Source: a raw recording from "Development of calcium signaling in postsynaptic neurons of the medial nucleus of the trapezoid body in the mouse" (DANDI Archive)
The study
The medial nucleus of the trapezoid body (MNTB) is an auditory brainstem relay of glycinergic neurons, each driven by a giant glutamatergic synapse, the calyx of Held. Calcium was imaged in slices from mice aged one day to three weeks (hearing starts at about day 12) during receptor agonists or trains of electrical stimuli.

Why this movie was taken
It is one of many recordings comparing ages and receptors; nobody chose it for what it shows. NMDA, an agonist of NMDA-type glutamate receptors, was applied to a slice from a male mouse at postnatal day 21. Left: widefield GCaMP fluorescence (brighter as calcium rises), not bleaching-corrected. Right: change from the first 40 s, smoothed and roughly bleaching-corrected using the last 40 s; dark grey is none, black -1.7%, white +5.0%. Paired light and dark edges suggest movement, slowly darkening cells may be bleaching, and bands or uniform shifts may be optical. Motion is uncorrected. The clip runs 0 to 594.5 s in 100 frames, about 6 s apart (every second raw frame, pixels binned 4x4). Drug times and dose, and spatial scale, are not recorded; the view may be rotated or mirrored.

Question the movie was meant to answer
Does calcium in MNTB cells change when NMDA is applied at this age, and if so where and when?

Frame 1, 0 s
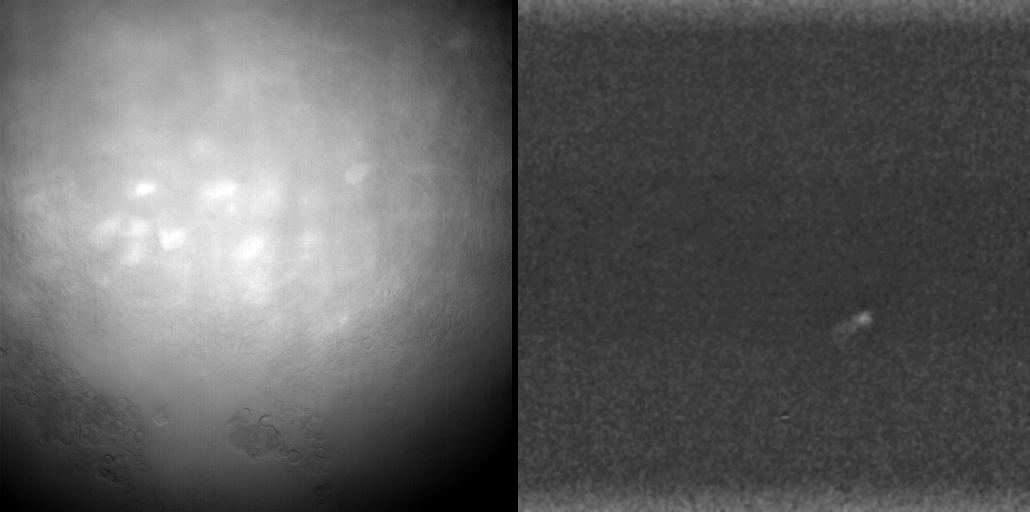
The MNTB is an auditory relay in which each principal neuron is driven by one calyx of Held and sends glycinergic inhibition to other brainstem nuclei. Calcium can enter these neurons through NMDA receptors, which need glutamate (or NMDA), a co-agonist and enough depolarization to relieve magnesium block, and through voltage-gated channels opened by that depolarization. Pumps, exchangers and buffers then restore rest. In other work, NMDA-receptor expression at this synapse falls during development, yet receptors are not lost: after hearing onset MNTB neurons are described as using mainly GluN2A/2C types [PMC5541344]. At P21 the test is therefore whether the remaining receptors, synaptic or extrasynaptic, can raise somatic calcium.

The cells appear to be at baseline. A cluster of blurred bright patches, probably GCaMP-expressing somata below the focal plane, and one sharper oval soma beside it stand out from diffuse tissue fluorescence. Their brightness reflects expression and depth as well as calcium, so it does not show that they are active. In the change map these somata are indistinguishable from background. The exception is a small elongated spot away from the cluster, above its own early average. It could be a brief spontaneous calcium rise in a process or small cell; one frame cannot establish this, or exclude local movement. The brighter bands at the field edges are probably optical.

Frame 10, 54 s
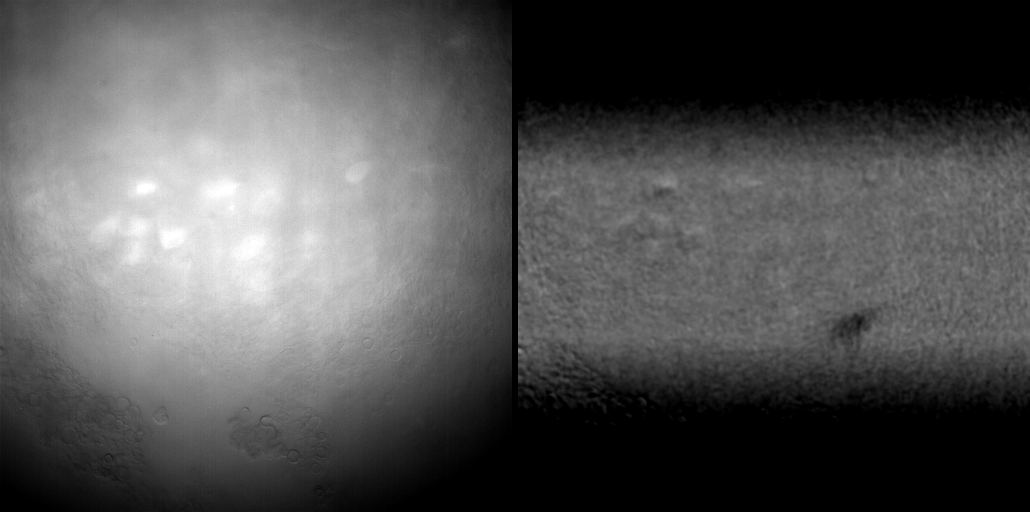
The MNTB somata show no convincing calcium response yet. The clustered cells and the sharper oval soma keep nearly the same GCaMP brightness, and the faint marks that appear on them from 36 s are mostly paired light and dark edges, as expected if the slice shifts slightly. The overall lightening at 54 s, with black bands on either side, comes and goes between frames, so it is optical rather than a tissue-wide calcium rise. Because the drug time is unknown, this could mean NMDA has not yet arrived or that these cells respond weakly.

The small elongated structure away from the cluster does change: its excess over the adjacent tissue is steady through 12 s, falls by over a third by 18 s and by over half by 24 s, then levels off. Calcium was probably high at the start and was then cleared from a process or small cell, so the earlier suggestion of a brief rise is better read as a decline whose onset was not recorded. Refractile cells right beside it stay sharp and in place while it fades, so a loss of focus or a shift of the tissue is unlikely. It precedes any other change in the slice and gives no evidence of NMDA action.

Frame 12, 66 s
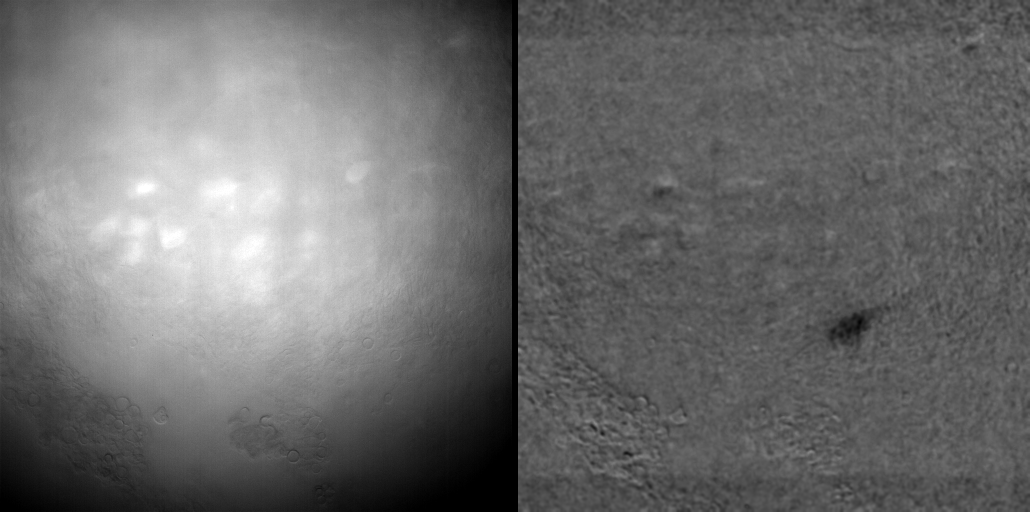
The MNTB somata still show no calcium response at 66 s. The clustered cells keep their GCaMP brightness, and the marks on them remain paired light and dark edges, now also faintly outlining the oval soma, which fits slow slice drift. With the optical bands nearly gone, no patch of tissue or soma stands out as brighter, so NMDA has either not reached these cells or is not raising their somatic calcium detectably.

The structure away from the cluster stays dim with no rebound, and because it persists as the bands fade, its dimming is local. Its reference includes its own bright start, so this probably reflects a return to resting calcium rather than a fall below it; it faded while the cells beside it stayed in focus. It now looks like a body about as large as the somata, with a tapering extension, so the earlier "process or small cell" was probably too narrow: it could be a weakly labelled or deep neuron, or a glial cell.

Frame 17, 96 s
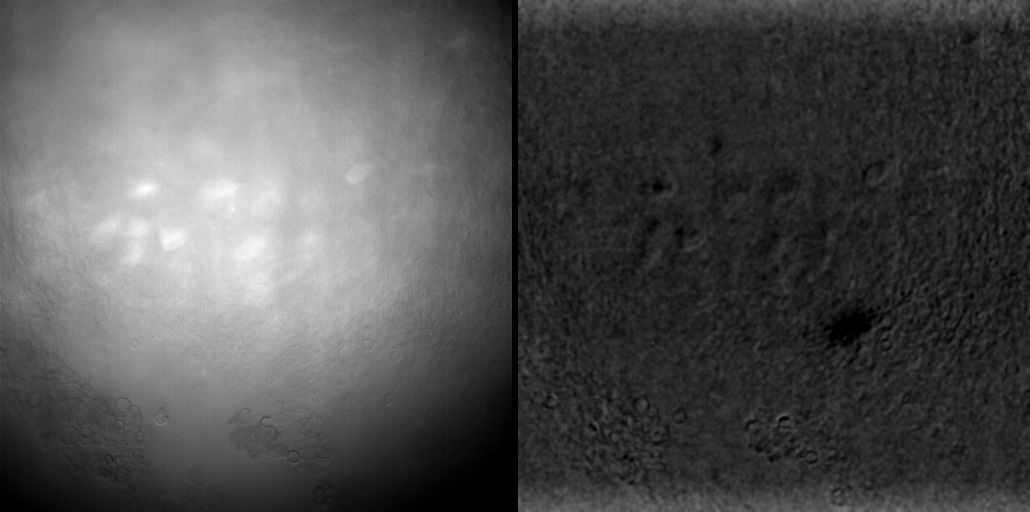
The MNTB somata still show no calcium rise by 96 s. From 78 s the oval soma and several cluster cells carry clearer light and dark edges that keep the same form through 96 s, so the slice has probably settled into a slightly shifted position; calcium entry through NMDA receptors should instead brighten whole cell bodies. One cluster soma and a small spot above the cluster look slightly dark, which could be drift or bleaching and is too weak to call a calcium fall. The darkening of nearly the whole field at 96 s is abrupt and shared by cells and background, so it is optical.

The separate structure stays dim, and its apparent deepening at 96 s comes with that field-wide shift. A low signal held this long, with no rebound, still fits calcium resting after an early high. Its extension is no longer distinct from the surrounding texture, so its shape cannot settle whether it is neuron or glia.

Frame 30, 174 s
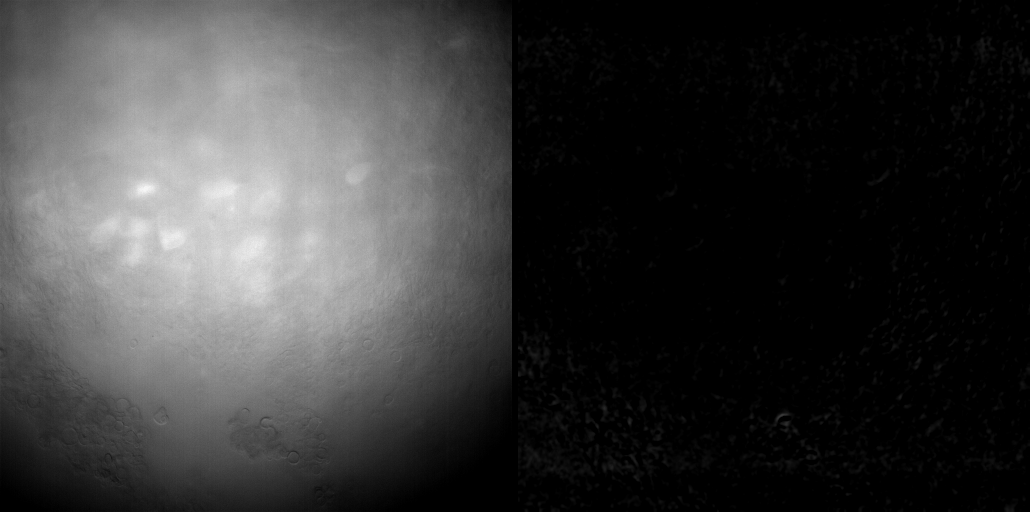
The MNTB somata still show no calcium rise through 174 s. From 108 to 150 s the cluster cells and oval soma keep the same light and dark edges, with the dark parts slightly broader on several cluster cells. Measured against the tissue beside them, the brighter somata hold steady or fade slightly, which is too small to call calcium extrusion. In three younger slices of this series (P7 and P14), NMDA began to raise fluorescence between about 150 and 180 s. If the timing was similar here, these P21 neurons are not responding promptly.

The whole field falls in two stages: about 2.5% between 84 and 114 s, then, after a pause, about 1.5% more from 150 s, until nearly all tissue lies at or below the map's -1.7% floor. Cells and background share the fall, so a change in illumination or imperfect bleaching correction is likeliest. A slow tissue effect of NMDA, such as swelling or altered autofluorescence, is untested, and the first stage precedes the younger slices' responses. The floor now hides small changes in the map, but the fluorescence itself still shows each soma against its surroundings.

The separate structure stays low without rebound through 162 s. Its disappearance at 174 s is that floor, not calcium recovery.

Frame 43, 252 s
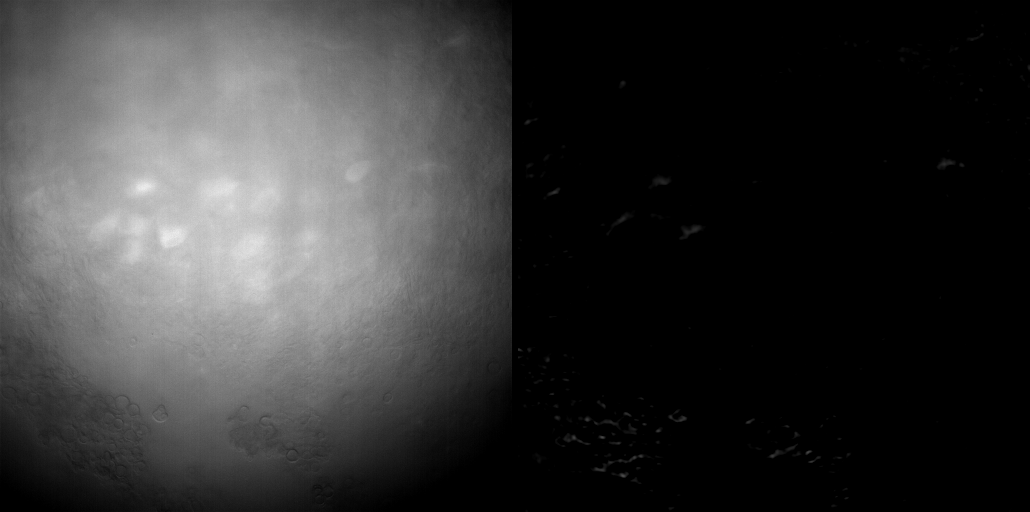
One soma in the MNTB cluster, a sharp-edged bright cell, now shows a calcium rise, the first convincing candidate for a response. Against the tissue around it, its GCaMP signal is flat to about 198 s, then climbs to 240 s, a gain of about 0.8% of tissue fluorescence and roughly 17% of the cell's own excess brightness. The whole cell body brightens, and the slice drifts by under 0.1 pixel per frame meanwhile, so neither displacement nor a sharper focus explains it well. A slow, sustained climb fits entry through remaining NMDA receptors, or voltage-gated channels they open, outrunning pumps and exchangers. It falls in the period when younger slices of the series respond to NMDA, but a spontaneous rise is possible.

The other cluster cells and the oval soma stay level or dim slightly. The tissue shows none of the 3-8% rise typical of those younger slices, only a shared fall that turns the map fully black by 198 s and hides this cell there.

Between 240 and 252 s the tissue shifts abruptly. Light rims appear on the same side of several cluster somata, and on refractile, apparently unlabelled surface cells, so this is movement. The younger slices also jump at 231-246 s, so a solution change is likely, perhaps the start of washout, though none is recorded.

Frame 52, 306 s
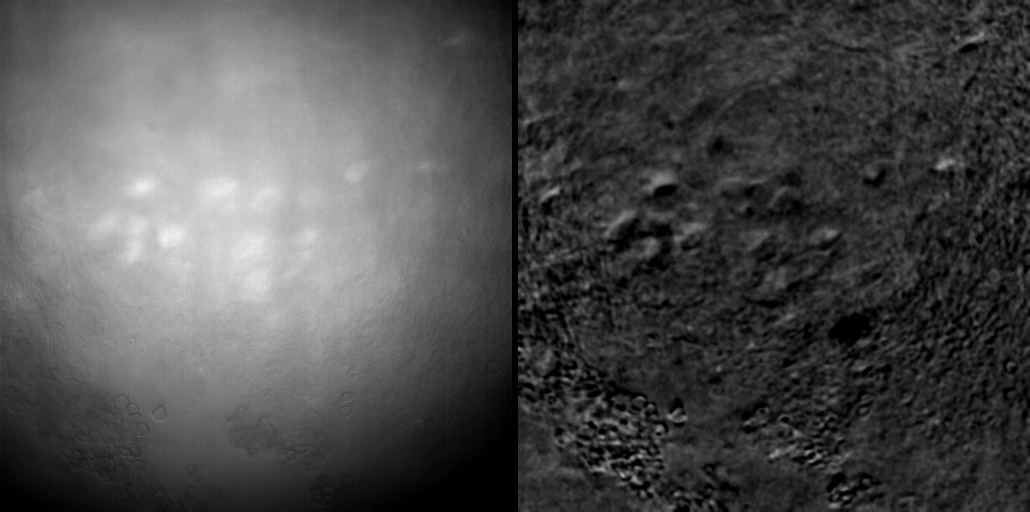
The brightened soma in the MNTB cluster reaches its highest GCaMP signal at about 264 s, then loses roughly half its gain by 306 s. Pumps, exchangers and buffers clearing calcium once entry slows would produce this gradual fall. Some of the last step up, after 252 s, could come from the slice shift, but most of the rise preceded it. The decline is measured against adjacent tissue, so the optical changes do not cause it; blurring may contribute.

No other soma gives a clear rise. The shared signal climbs back above the map's floor between 252 and 264 s, in cells and background at once, followed by banded flicker, so it is optical. Its speed also weakens the earlier suggestion that NMDA-induced swelling caused the preceding fall.

Most cluster somata pair light rims on one side with dark edges on the other, extending the displacement seen at 252 s. These somata and the oval one also look more blurred, so the slice has changed focus as well as position, and a neighbour that lightens slightly is better explained by this. A small or local response in other cells could still be masked.

The separate structure reappears still dark. Its low signal has probably persisted for minutes, consistent with resting calcium after an early high.

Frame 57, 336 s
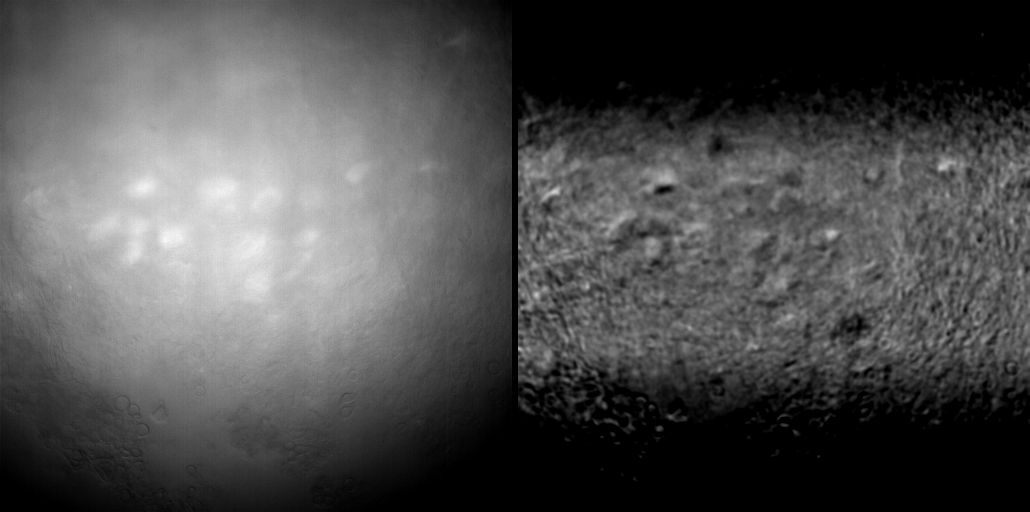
The soma that brightened keeps losing GCaMP signal through 336 s, approaching its earlier level, as expected if calcium is still being cleared. The loss is slow and mixes with a general softening of the cluster cells, so its exact time course is uncertain. The other MNTB somata show no clear calcium rise. Light and dark edges on several of them and on the oval soma soften after about 318 s because the slice moves partly back towards its early position; its focus does not return, since the cells remain blurred. The gradual lightening of the central tissue takes in cells and background within a sharply bounded band that appears abruptly at 312 s, so it is optical rather than NMDA-driven calcium entry.

A small labelled structure beyond the oval soma stays light throughout, with no onset here, so displacement explains it as well as raised calcium. Nearby, a faint streak and radiating texture become clearer from 318 s. These could be glial processes, a small vessel or fibres coming into focus; a weak calcium rise in processes is possible but unproven.

The separate structure remains darker than its surroundings in the map. Its apparent weakening by 336 s reflects the band, because its fluorescence relative to adjacent tissue is unchanged.

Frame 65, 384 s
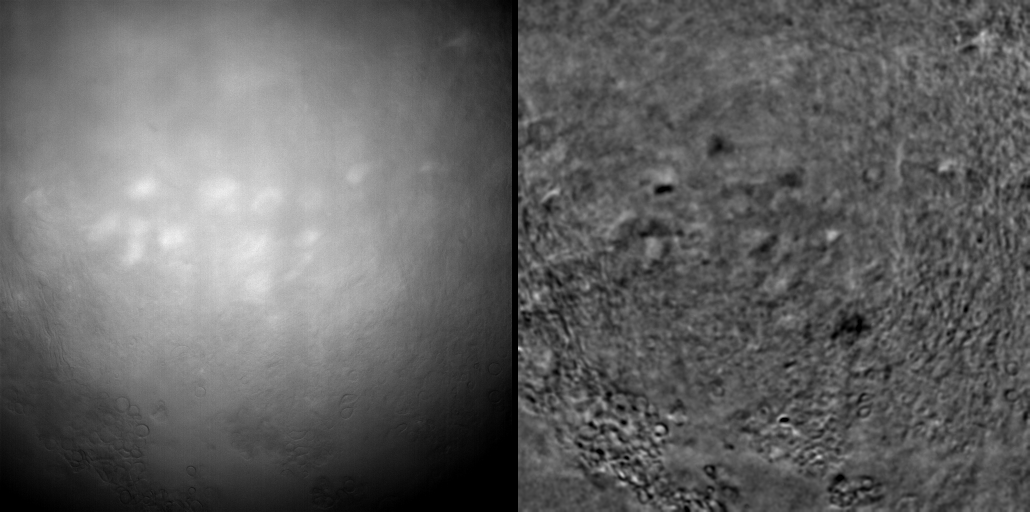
The soma that brightened earlier is back at its former GCaMP level against the tissue by about 372 to 384 s, so its calcium rise has ended or faded below detection. Softer focus probably adds to the fall. No other MNTB cell body brightens as a whole through 384 s, and this is a stronger negative result because the optical bands clear between 366 and 384 s, bringing nearly the whole field back above the map's floor. The cluster cells and oval soma keep the light and dark edges of a displaced slice. Several cluster somata are on balance slightly darker than the tissue around them, which fits bleaching of their brighter GCaMP or lost focus better than calcium extrusion.

The light structure beyond the oval soma and the nearby streak hold steady. Without an onset or decay, the streak is more likely a vessel, fibre or process shifted in position than one responding to NMDA.

The separate structure stays clearly dark, with no recovery. This fits a cell resting after an early high.

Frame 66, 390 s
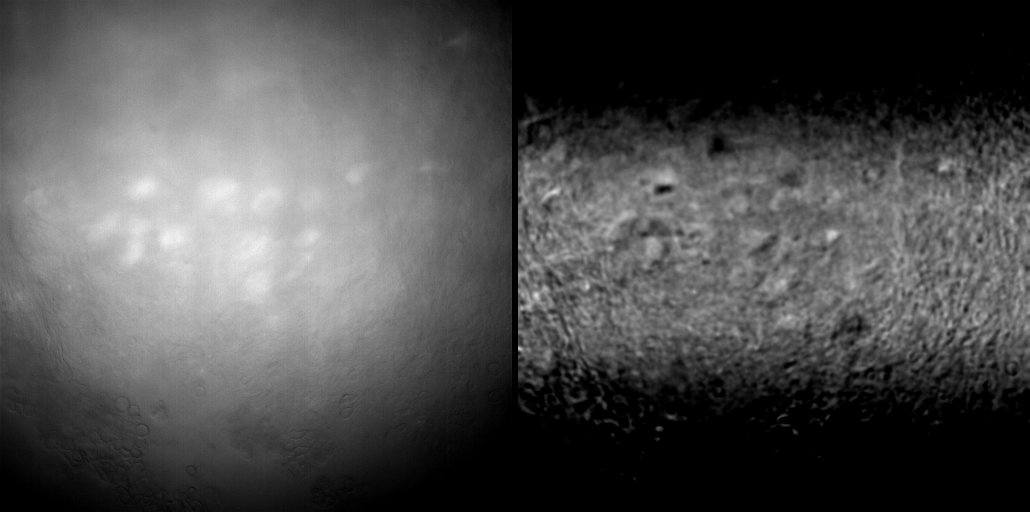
The MNTB somata show no calcium response between 384 and 390 s. The abrupt central lightening with black margins crosses cells and background alike within one frame interval, so it is the optical banding returning, not NMDA driving calcium into the tissue. The cluster lies inside the still-readable band, and its cells keep nearly the same GCaMP contrast and the same displacement edges. A few cluster somata look slightly lighter against their surroundings and one dark patch softens, but these changes are no larger than the frame-to-frame flicker and are not evidence of calcium entry.

The oval soma keeps its faint rim, and the light structure beyond it and the nearby streak hold their form. The separate structure stays darker than the tissue around it despite the overall lightening, so its low signal is still local, as expected of a cell that remains at rest.

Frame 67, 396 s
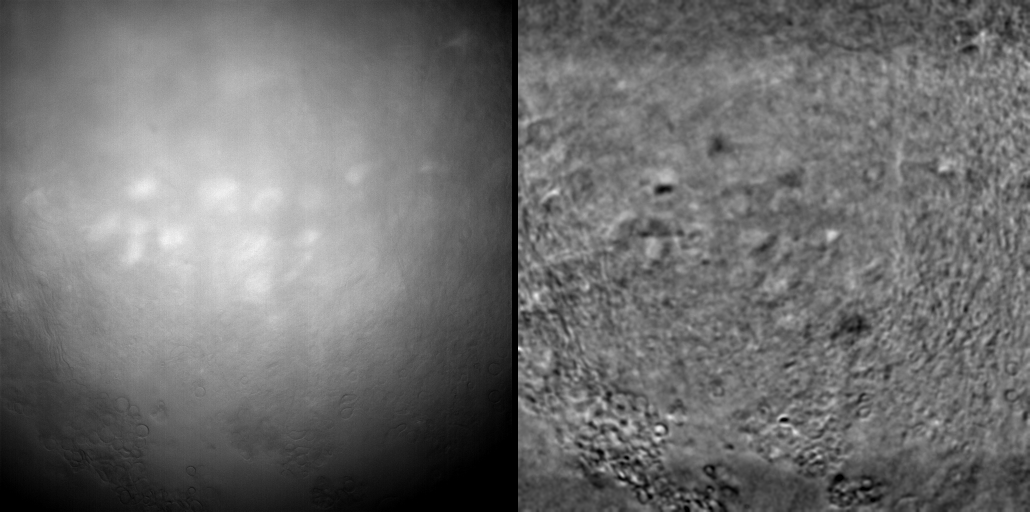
The MNTB somata show no calcium response at 396 s. The optical bands vanish within one frame interval and nearly the whole field becomes readable, yet no cell body brightens as a whole. The cluster cells keep the same GCaMP contrast and the same displacement marks, including the compact light patch on one soma at the cluster's edge, which is no clearly brighter than at 390 s. The slight lightening of a few somata noted at 390 s does not grow into a response.

The unlabelled surface cells, readable again, carry strong light and dark outlines, so the slice remains displaced or refocused relative to its start. The separate structure and the small spot above the cluster both stay dark with the bands gone, confirming that these are local changes. If NMDA followed the timing suggested by younger slices of this series, its application has probably passed. Apart from the one soma that rose and recovered, it has left no sustained somatic rise above this background, though brief or small ones could have been missed.

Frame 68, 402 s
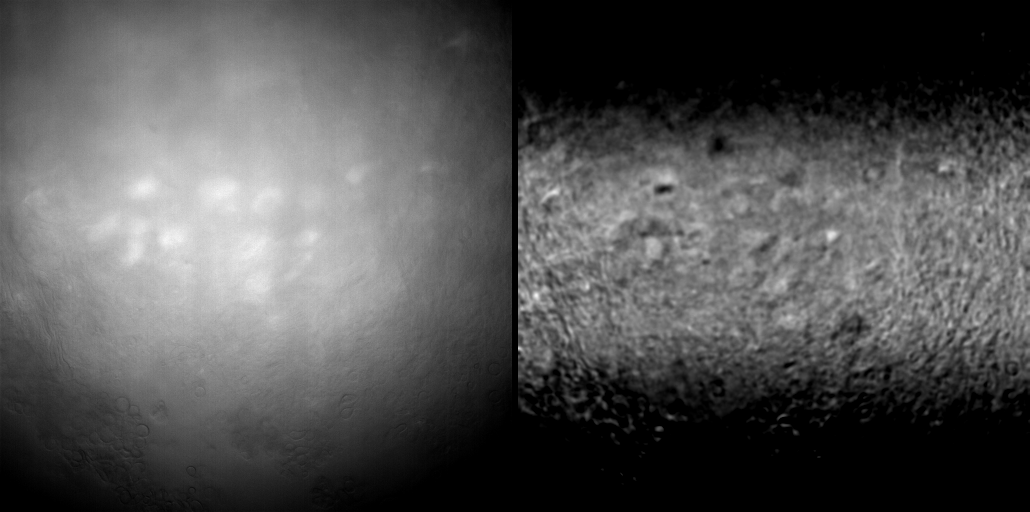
The MNTB somata show no calcium response between 396 and 402 s. The central lightening with black margins returns within one frame interval and crosses cells and background alike, so it is the optical banding again. Inside the readable band, the cluster cells keep their GCaMP contrast and displacement edges, and the compact light patch on the soma at the cluster's edge is unchanged.

A few cluster somata again look slightly lighter and one dark patch softens, much as at 390 s. Because these small differences seem to come and go with the band, they more likely reflect the optical disturbance than repeated calcium entry through NMDA receptors, which would be expected to build up and decay on its own schedule.

The separate structure and the small spot above the cluster stay dark in both optical states, so their low signals remain local. For the structure this fits resting calcium; the spot's cause is unresolved.

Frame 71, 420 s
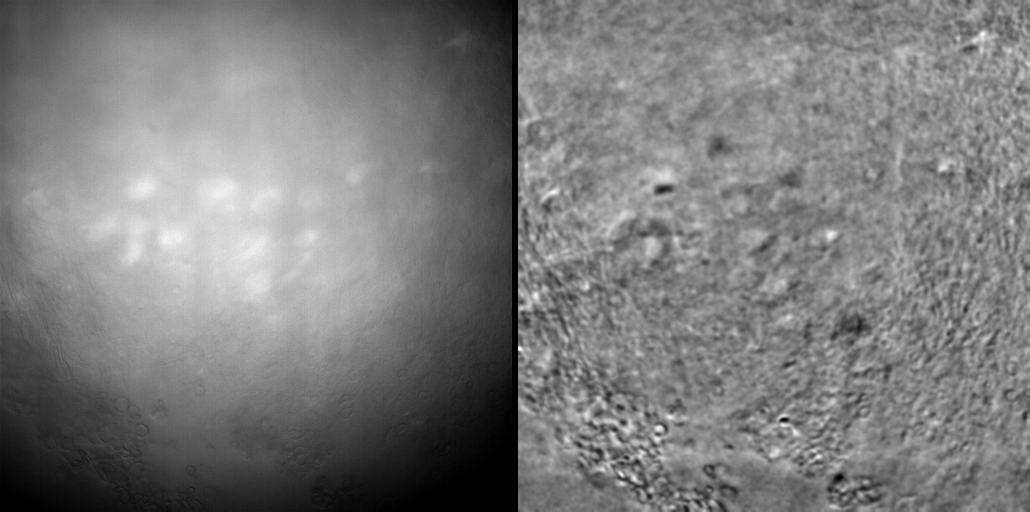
The MNTB somata show no new calcium response through 420 s, now under some of the most favourable viewing of the recording. The optical bands flicker at 408 and 414 s and are gone at 420 s, leaving the whole field evenly readable and slightly above its early level in the corrected map. Cells, background and the slice margin share that lift, so it is not NMDA-driven entry. The cluster cells, the oval soma and the compact light patch at the cluster's edge keep the same marks in every optical state, as expected from a displaced or refocused slice.

The light structure beyond the oval soma and the streak also hold steady. The small spot above the cluster looks paler when the bands recede and darker when they return, so this variation is optical, not calcium recovery. The separate structure stays dark. Judged by the younger slices of the series, NMDA has probably come and gone by now, so most somata at P21 either did not respond or responded too weakly or briefly to detect here.

